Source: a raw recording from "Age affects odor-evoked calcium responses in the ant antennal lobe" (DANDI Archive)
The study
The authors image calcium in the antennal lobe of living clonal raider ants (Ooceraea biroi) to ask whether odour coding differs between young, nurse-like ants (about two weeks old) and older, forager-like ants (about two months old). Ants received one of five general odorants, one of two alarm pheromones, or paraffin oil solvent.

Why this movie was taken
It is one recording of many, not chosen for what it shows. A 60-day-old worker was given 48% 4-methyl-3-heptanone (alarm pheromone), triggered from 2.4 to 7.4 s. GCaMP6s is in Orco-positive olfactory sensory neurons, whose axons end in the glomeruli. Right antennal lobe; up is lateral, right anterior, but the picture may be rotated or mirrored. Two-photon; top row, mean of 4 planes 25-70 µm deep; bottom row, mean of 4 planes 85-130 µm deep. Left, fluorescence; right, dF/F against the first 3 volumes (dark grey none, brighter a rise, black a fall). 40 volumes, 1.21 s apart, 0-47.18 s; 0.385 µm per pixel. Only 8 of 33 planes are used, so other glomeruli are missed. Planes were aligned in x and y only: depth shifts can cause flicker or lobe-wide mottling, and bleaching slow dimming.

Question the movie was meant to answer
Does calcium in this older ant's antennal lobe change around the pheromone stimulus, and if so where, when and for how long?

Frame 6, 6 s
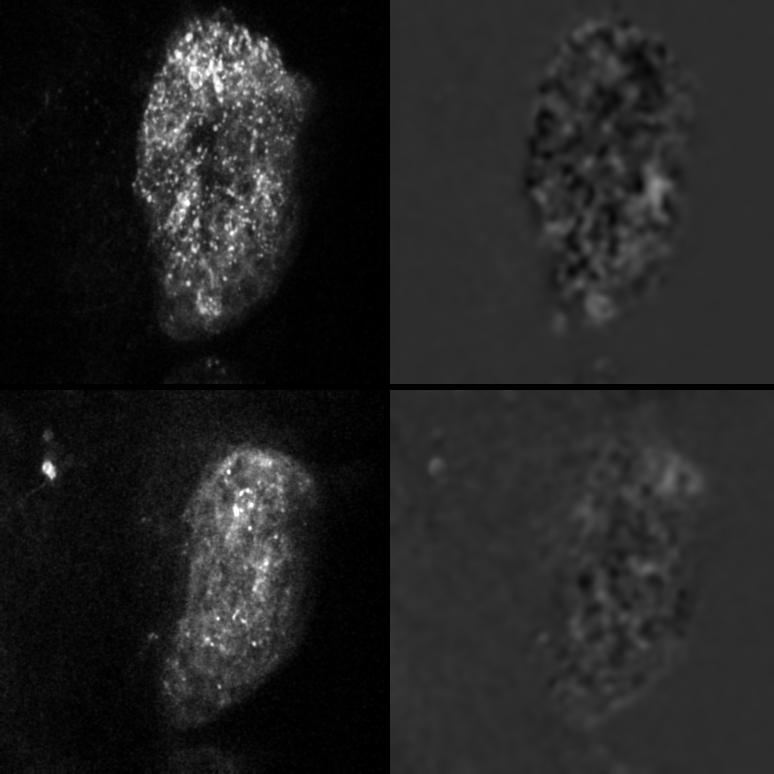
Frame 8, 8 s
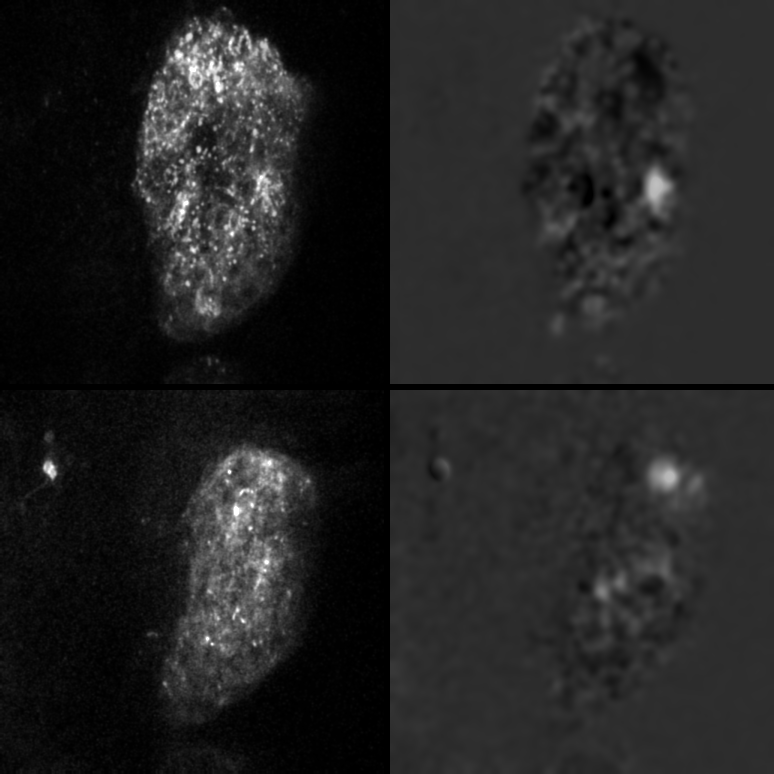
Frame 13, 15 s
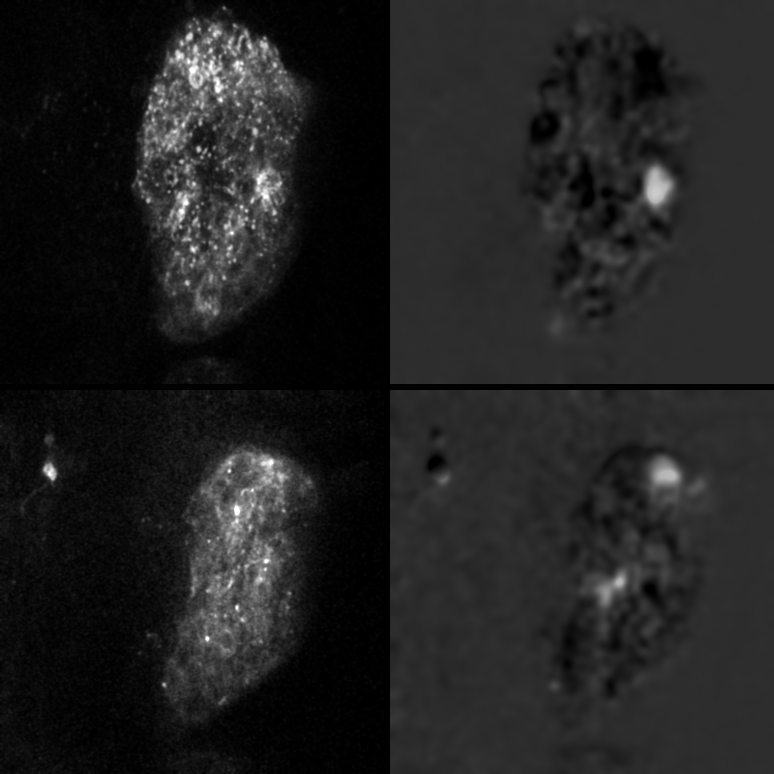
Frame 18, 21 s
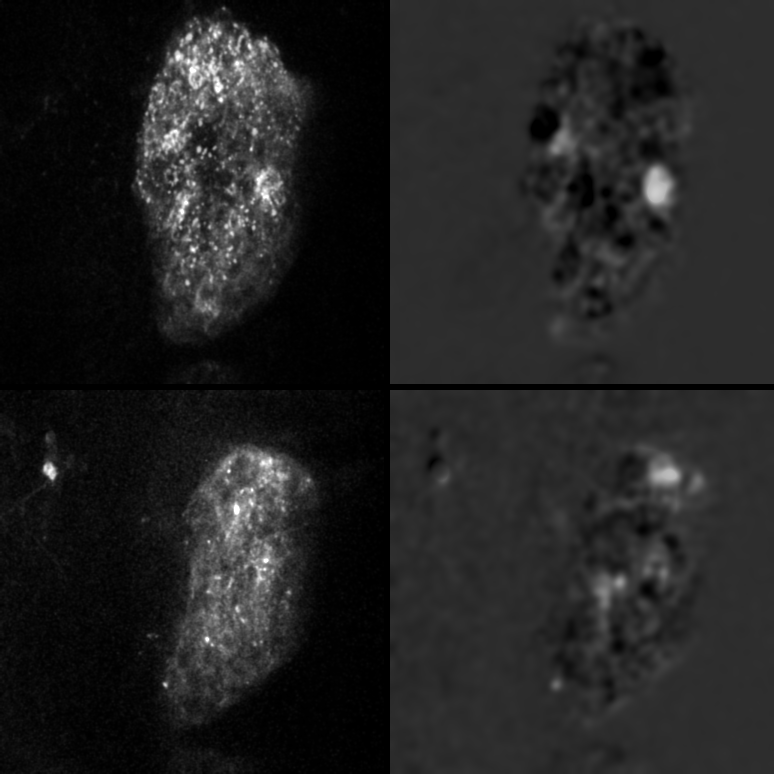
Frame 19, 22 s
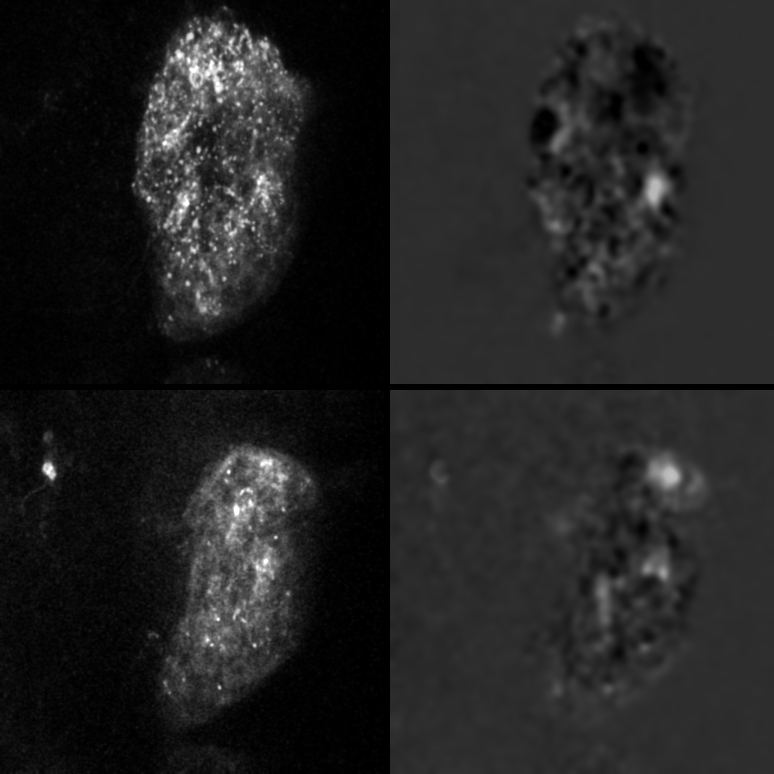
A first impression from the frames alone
Sensory terminals hold calcium high for about 40 s after a 5 s pheromone pulse. Frames: both sites emerge by about 5-6 s, keep climbing after the trigger closes at 7.4 s, plateau, and are still raised at 47 s. The flank hardly changes during 29-33 s, when the tissue is nearly still. Established knowledge: GCaMP6s decay alone should not hold a plateau this long. Inference: the receptor neurons probably keep firing. Lingering odour, weak adaptation, slow receptor switch-off or slow presynaptic calcium clearance could each cause this. A tonic alarm input could keep the ant alert after the odour plume has passed.

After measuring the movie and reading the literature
Ant smell nerves stay active after odour pulse
In an ant's brain, two clusters of smell-nerve endings brightened around a 5-second puff of alarm pheromone and faded only partly over the next 40 seconds; an ordinary odour given to the same ant produced an even longer glow, and whether the odour itself had gone was never measured.

What was not tested comes first: no odour trace, antennal spikes, solvent or dose series is available, so why the signal persists stays inferred.

What is seen: axon terminals of smell neurons in this two-month-old ant hold raised calcium long after a 5 s puff of 4-methyl-3-heptanone. The brain flips between two depths and the baseline straddles both, so I compared like with like. In the usual position the flank is up 94% at 10-16 s, 80% at 28-33 s and 46% at the end; the corner 81%, 63% and 37%. The 99th percentile of random lobe sites is 12-26%, though the late corner only just exceeds the largest of them. In the other position both are also raised. So the spot's jump between planes is motion, but the rise is not. Four-plane averaging could mix neighbours and hide others; it does not readily create a rise in both states.

The flank-position response occurs in 3 of 4 pheromone movies (2 of 3 ants), and in all three keeps at least 60% of its early level at 28-33 s. The corner is sustained in only 1 of 4; the same ant's second trial shows almost nothing there, but that trial moved badly.

Long tails do not need an alarm compound. In the same ant one ethylpyrazine movie shows a corner plateau twice as large that does not decay by 47 s. In a young ant 3-hexanone decays to 26-57% by 28-33 s at all 16 sites measured, faster than the pheromone flank, so "ordinary odours last as long" holds for one odour of two.

A strong source, clinging odour and sensitive receptors would give a plateau then a fall. That shape fits the main flank, main corner and the second ant's flank, but not the same-ant repeat or the ethylpyrazine corner. In the second ant three weak sites reset by 13-14.5 s while the flank persists to 29 s. This argues against universally slow calcium clearance, but cannot separate residual odour on a sensitive receptor from a receptor that stays on. Continued firing is plausible but unmeasured; the alertness idea is speculation.

The source paper sums responses over frames 6-40 and, by its captions, plots them; it mentions slow decline only for 3-hexanone. Fly studies report receptor-axon calcium outlasting odour, and prolonged high-dose activity of unresolved cause. The companion Cell 2023 paper could not be opened. I rate this a real but mostly ordinary result. What is left is the duration for this pheromone and the different reset speeds of glomeruli in one recording, which needs an odour trace to interpret.

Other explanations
1. Receptor-specific firing that persists after odour has gone (first reader's favoured reading), about 20%. For: different decay among sites in one recording. Against: nothing decisive; residual odour on receptors of different affinity gives the same.
2. Slow terminal calcium clearance or presynaptic modulation, about 18%. For: in flies terminal calcium stays sustained while firing adapts, and terminals can show prolonged calcium kinetics. Against: three fast sites in the second ant show it is not universal.
3. Alarm-specific tonic signal, about 7%. For: the main flank decays more slowly than 3-hexanone sites. Against: ethylpyrazine corner lasts longer (1 movie, different glomerulus), and a weak ethylpyrazine response at the flank position keeps 80-95% at 28-33 s. Few movies, so narrowed rather than excluded.
4. Depth motion, drift or display as whole cause, under 5%. For: mixed baseline, two depth states. Against: rises within both states, random-site null, repeat in another ant with little motion.
5. Corner only: ethylpyrazine carry-over. The corner responds twice as strongly to ethylpyrazine and hardly to the repeat pheromone trial. Trial order is unknown and the repeat is motion-ridden at another depth. Not excluded.

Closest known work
Nearest opened: PMC11265976: same recordings, glomerular time series and area to frame 40; comments on slow decline only for 3-hexanone. Left as new: the stated duration for 4-methyl-3-heptanone and the contrast between fast and slow sites.
PMC5960692 (opened): fly receptor-axon calcium, a median 27% of responses classed as prolonged beyond a 10 s odour with measured offset. Differs: fly, general odours; most positive responses reach baseline within the 20 s recording.
PMC4994068 (passages): high doses prolong fly receptor firing and terminal signals; lingering odour versus intracellular cascade left open. Same ambiguity, shorter (seconds).
PMC6581506 (passages): fly terminal calcium sustained while firing adapts, during continuing odour rather than after it.
PMC6038709 (passages): Na/Ca exchanger shapes calcium decay in fly olfactory neurons; antenna, bath agonist.
PMC10334690 (Hart 2023, Cell): tried, not in open collection; may already show the kinetics.

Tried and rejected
Motion as sole cause: rejected by within-state measures and random-site null. Duplicate frames: none. Display saturation: rejected. Corner as a reproducible pheromone site: not supported. Universal plateau-then-fall shape: not supported, fails in the same-ant repeat and ethylpyrazine. Early anterior-pole spot at 4-8 s as an internal clock for odour removal: too noisy. Other2 site (203, 177): climbs steadily to +1.0, at the lobe's medial edge; not counted as an odour response. Other6 shallow sites: dominated by motion.

Averaging and excerpting: each row is a mean of 4 planes 15 um apart with x-y alignment only. This could dilute or mix neighbouring glomeruli, hide responders and move a spot between rows (it did). It cannot easily create a rise that persists in both depth states. Whether raw single planes show the same time course was not testable. The clip ends at 47 s, so total duration is a lower bound.

